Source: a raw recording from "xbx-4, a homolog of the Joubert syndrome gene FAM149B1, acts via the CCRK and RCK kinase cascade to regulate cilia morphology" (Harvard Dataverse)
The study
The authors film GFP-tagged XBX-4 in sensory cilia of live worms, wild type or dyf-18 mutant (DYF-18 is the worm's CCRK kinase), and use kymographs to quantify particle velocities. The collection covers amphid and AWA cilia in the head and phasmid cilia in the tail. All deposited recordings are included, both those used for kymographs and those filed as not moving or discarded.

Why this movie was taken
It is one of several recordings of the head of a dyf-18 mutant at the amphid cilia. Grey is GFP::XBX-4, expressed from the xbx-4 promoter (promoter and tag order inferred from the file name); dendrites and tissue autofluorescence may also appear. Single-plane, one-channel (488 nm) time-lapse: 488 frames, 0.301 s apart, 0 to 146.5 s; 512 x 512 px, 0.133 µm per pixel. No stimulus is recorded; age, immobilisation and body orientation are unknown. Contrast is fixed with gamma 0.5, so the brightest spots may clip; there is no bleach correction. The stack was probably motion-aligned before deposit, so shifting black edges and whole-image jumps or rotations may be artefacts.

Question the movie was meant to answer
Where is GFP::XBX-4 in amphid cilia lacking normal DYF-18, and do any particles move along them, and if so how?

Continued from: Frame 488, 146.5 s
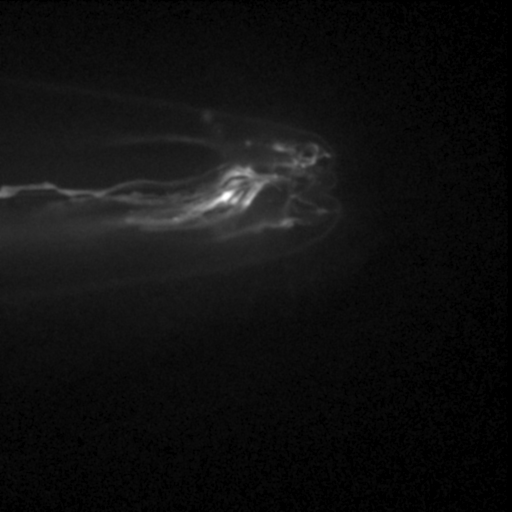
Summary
Amphid neurons extend dendrites to the nose, where cilia bundled in a glial channel sense chemicals. In wild type, kinesin-II and OSM-3 carry IFT trains outward, and dynein returns them. DYF-18 helps tune this system; its loss elongates cilia [PMC9391949].

At 0 s, GFP::XBX-4 already labels a converging bundle of bright rods (probable cilia or bases), trailing dendrites, and a ring and thin branches near the lips. This arrangement persists to 146.5 s. The dendritic bead and swellings stay put, and no bright particle advances along the rods, so most XBX-4 is either anchored or replaced as fast as it leaves. Total signal falls by about half, which bleaching largely explains.

A fast speck at about 65–67 s (roughly 6 µm/s) moved tailward outside the body and was probably debris. The head or focus tilted briefly at about 35–42 s. Focus also drifted slowly until 99.6 s, when an abrupt shift sharpened short patches on neighbouring rods; these held position and dimmed as focus slid back. Most other small displacements were rigid steps of about 0.1 µm shared by the whole head, rods included, fitting alignment of the recording.

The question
The movie answers partly. The location is fairly clear at tissue level: XBX-4 lies in the amphid bundle, dendrites and endings near the lips throughout. Its place within a cilium is uncertain, because no marker defines base, middle or distal segment and the rods overlap.

Along the rods and dendrites no directed movement was found at 0.3 s steps. Spots a tenth as bright as the local signal, passing every few seconds, should have been detectable; weaker or rarer trains are not excluded. On one isolated thin branch near the lips, weak ripples moved toward the nose more than away from it between about 43 and 99 s, at roughly 0.4–0.7 µm/s. This is only a little above chance in one process, so it is a hint, not a velocity. Two wild-type recordings from the same study also gave no convincing directed movement, so the lack of clear trains cannot be attributed to losing DYF-18.

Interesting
1. The bright rods converge roughly 8–9 µm behind the nose, while signal ahead is thin and sparse. XBX-4 may concentrate in distal dendrites and proximal cilia, with little in distal cilia, or those cilia may lie out of plane. A bright bundle ending short of the nose also appears in one wild-type recording, so it need not be a mutant feature. Confidence is moderate for the pattern, low for the cause. Co-imaging transition-zone and axoneme markers in z-stacks would test this.

2. Short XBX-4 patches sit side by side on neighbouring rods, clearest after 99.6 s but visible as brighter points from the start. They could be protein anchored or waiting at ciliary bases, or merely overlapping processes. I am fairly sure they are stationary, unsure what they are. A basal-body marker and photobleaching of one patch would distinguish these.

3. The ring and thin branches near the lips keep their shape throughout. They could be curled or misplaced cilia, or normal endings of other sensory neurons. A small loop near the lips also appears in one wild-type recording, which favours a normal ending for the ring; winding thin filaments appear in another dyf-18 recording but not clearly in the two wild-type ones. Confidence in the persistence is high, in the identity low. Cell-specific membrane markers in mutant and wild type would identify them, and the isolated branch is the best place to look for faint transport.

